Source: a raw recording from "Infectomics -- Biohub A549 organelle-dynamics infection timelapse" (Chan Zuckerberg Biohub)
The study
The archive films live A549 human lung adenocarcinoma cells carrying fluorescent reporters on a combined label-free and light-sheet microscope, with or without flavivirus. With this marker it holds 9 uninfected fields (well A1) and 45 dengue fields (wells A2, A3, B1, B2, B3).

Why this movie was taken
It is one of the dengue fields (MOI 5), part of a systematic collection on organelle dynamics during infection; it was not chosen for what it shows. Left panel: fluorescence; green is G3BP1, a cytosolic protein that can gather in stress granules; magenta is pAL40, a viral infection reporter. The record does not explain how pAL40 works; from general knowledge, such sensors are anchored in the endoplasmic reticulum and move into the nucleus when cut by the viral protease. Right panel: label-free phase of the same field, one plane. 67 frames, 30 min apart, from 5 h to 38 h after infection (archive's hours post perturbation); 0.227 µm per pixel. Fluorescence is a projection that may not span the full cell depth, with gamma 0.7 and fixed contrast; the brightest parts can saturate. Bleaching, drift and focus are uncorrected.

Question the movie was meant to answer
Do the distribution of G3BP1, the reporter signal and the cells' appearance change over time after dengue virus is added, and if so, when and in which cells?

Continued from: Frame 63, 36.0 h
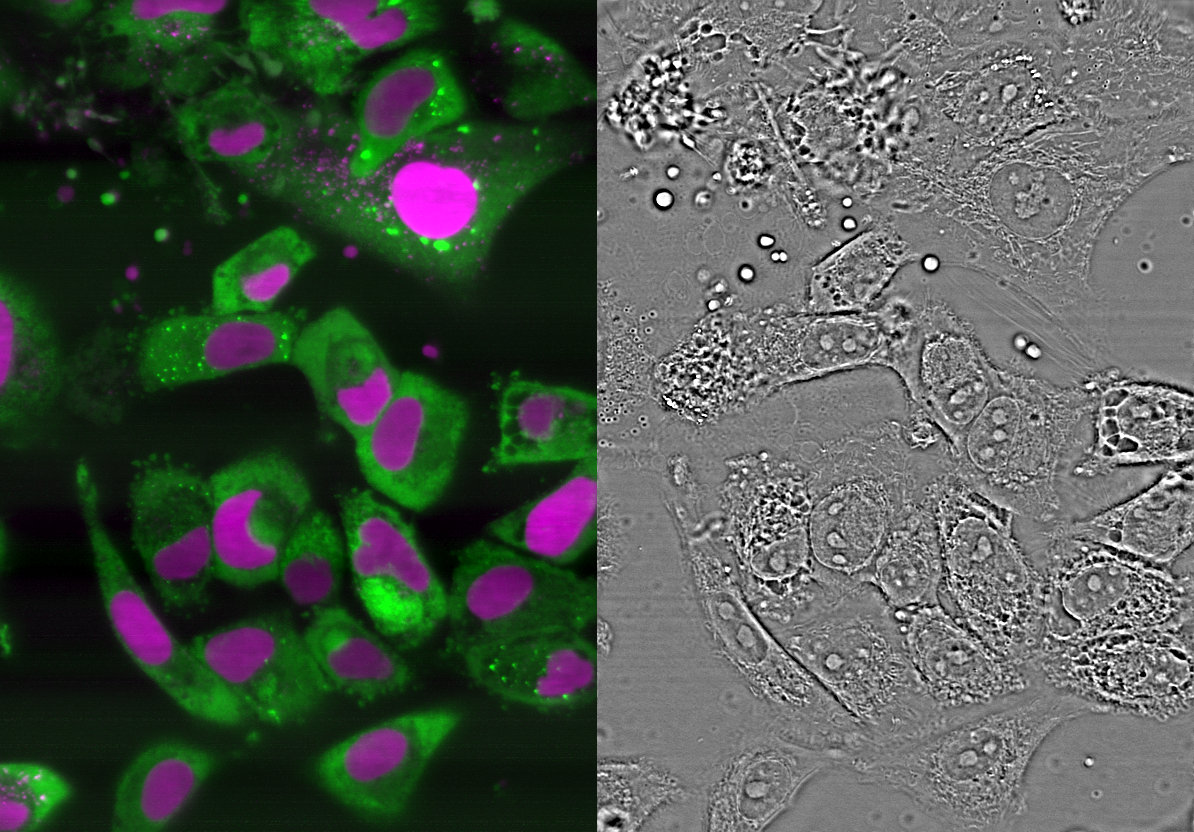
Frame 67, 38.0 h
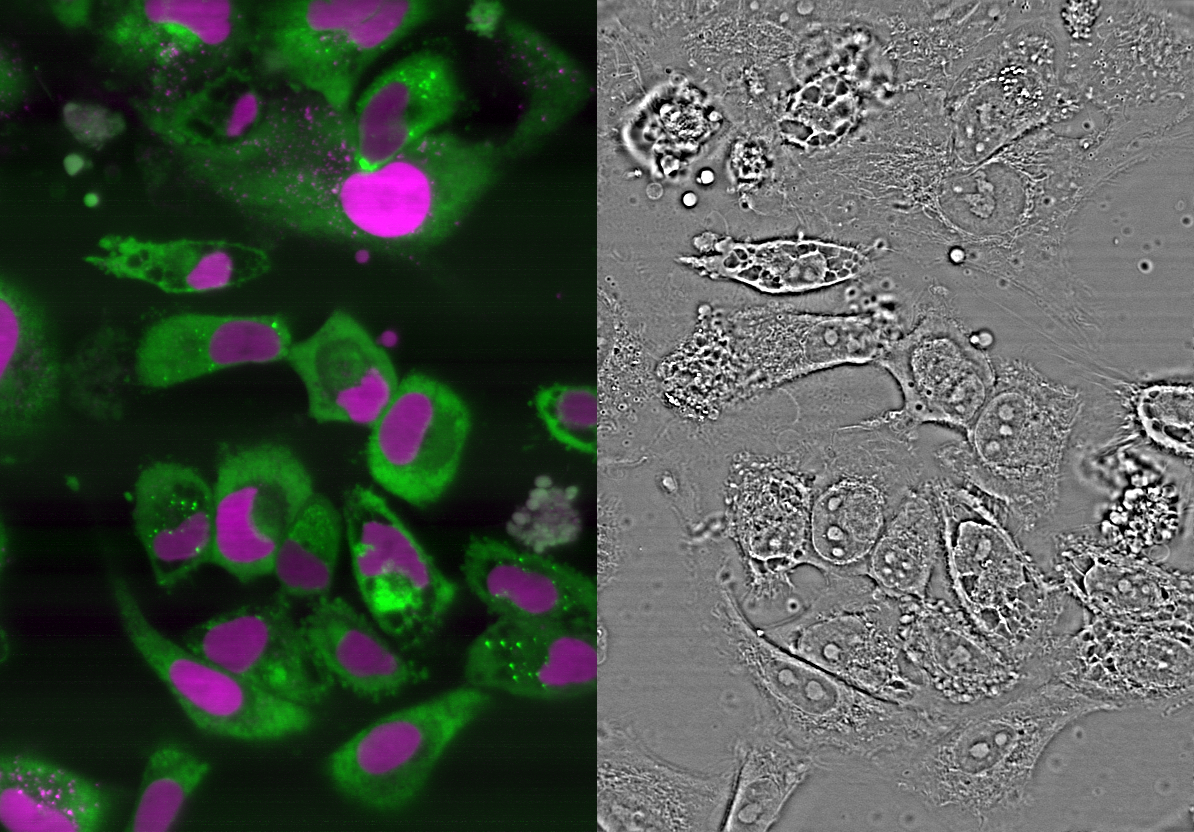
Stress responses keep turning over to the end without a common outcome. The speckled cell loses the candidate stress granules around its nucleus by 37.0 h while nuclear pAL40 stays near saturation; the bright body that remains lies in its neighbour's tip. Bodies also thin out in the paler-nucleus cell beside the former binucleate cell, but appear or multiply at the island's left side and are larger in the lower-right cell, consistent with dissolution, assembly and fusion running on separate clocks.

Vacuolation becomes more serious. The small cell above the paler-nucleus cell fills with G3BP1-excluding vacuoles from 36.5 h and narrows to a frothy spindle, yet retains nuclear pAL40. The right-hand vacuolated cell contracts without clearing, so the reversibility noted earlier is not general. Disturbed endolysosomal or ER membranes are possible sources.

A strongly pAL40-positive right-edge cell disappears from view by 36.5 h; a blebbing mass appears there by 37.0 h and loses its nuclear signal by 37.5 h, probably its apoptotic remains. Most other cells survive with pAL40-positive nuclei. Three uninfected fields over the same hours keep dark nuclei and mostly flat, spread cells, which ties these changes to the dengue wells, though not to a particular viral step.

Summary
In these A549 cells, pAL40 probably reports viral protease activity by moving from cytoplasm to nucleus, while G3BP1 reports stress by condensing with stalled mRNAs. At 5 h no measured nucleus exceeds 1.5 times its surrounding cytoplasm in pAL40; 44% do at 11 h and 86% at 14 h. Typical nuclear signal then plateaus until about 26 h and declines, by bleaching, dilution or loss of bright cells. One large cell lags: its nucleus rises from 29.5 h and is near plateau at 34 h. G3BP1 stays largely dispersed. The first candidate stress granules form at 11.0 h in one dim-nucleus cell and dissolve by 14.5 h; others appear from 15 h in a minority of cells and disperse, merge or re-form on separate schedules until 38 h. Some nuclei curve deeply around rounded cytoplasm from about 13 h. Reporter-positive cells still divide as late as 31.5 h, so protease activity, if that is the signal, does not block mitosis. Blebbing deaths, probably apoptotic, begin at 21 h and recur to about 37 h, several in cells that had formed G3BP1 bodies, though such cells also survive. Most cells in the field outlast the movie.

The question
Largely, once uninfected fields are included. All three readouts change. Nuclear pAL40 changes first and most widely, by 11–14 h. In two uninfected fields no more than 11% of measured nuclei pass the same threshold at any sampled time, and a third looks the same; a field from another dengue well rises over the same hours. So the nuclear shift belongs to the dengue wells rather than to time or division. G3BP1 changes only in some cells, as short episodes from 11 h, usually but not always in bright-nucleus cells; I saw no comparable bright bodies in the uninfected frames examined. Appearance changes later: vacuoles from 24.5 h and blebbing corpses from 21 h, whereas uninfected cells stay mostly flat, divide and crowd. Limits: the uninfected fields come from one well, there is no independent viral or granule marker, and nothing here says which viral step causes granules, vacuoles or death. In other work dengue and Japanese encephalitis viruses induced stress granules only when the host ATPase VCP was inhibited (PMC8857493), so few, transient responses would fit suppression that sometimes fails.

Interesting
1. Nuclei curve around rounded, G3BP1-poor cytoplasm, often without a dense G3BP1 body (24.0, 27.5, 38.0 h). In one cell the hollow is present at 14.5 h, before a G3BP1 body fills it at 16.5 h. Perinuclear ER compartments like those described for Zika and dengue viruses (PMC10754076) could press on the nucleus. Caution: shallower notches exist at 5 h and in uninfected cells, and a crude outline measure did not separate the fields. Stain NS4B, dsRNA, an ER and a Golgi marker, and score notch depth blind.

2. One large cell raises nuclear pAL40 at 29.5–34 h, about 20 h after most cells, while its cytoplasmic haze falls, and forms candidate granules at about 34.5 h that clear by 37 h. Yet the first granule cell, at 11 h, had a dim nucleus, so granules do not always wait for strong reporter cleavage. Track many cells, block late entry with a neutralising antibody, and test the granules with PKR loss or cycloheximide.

3. G3BP1-excluding vacuoles swell within half an hour (24.5–25.0 h) and clear in some cells by 26 and 31 h, but persist in shrunken cells at 38.0 h. I saw none this large in the uninfected frames examined. They may be swollen endolysosomes or ER. Add LAMP1, dextran and ER markers, and inhibit macropinocytosis.

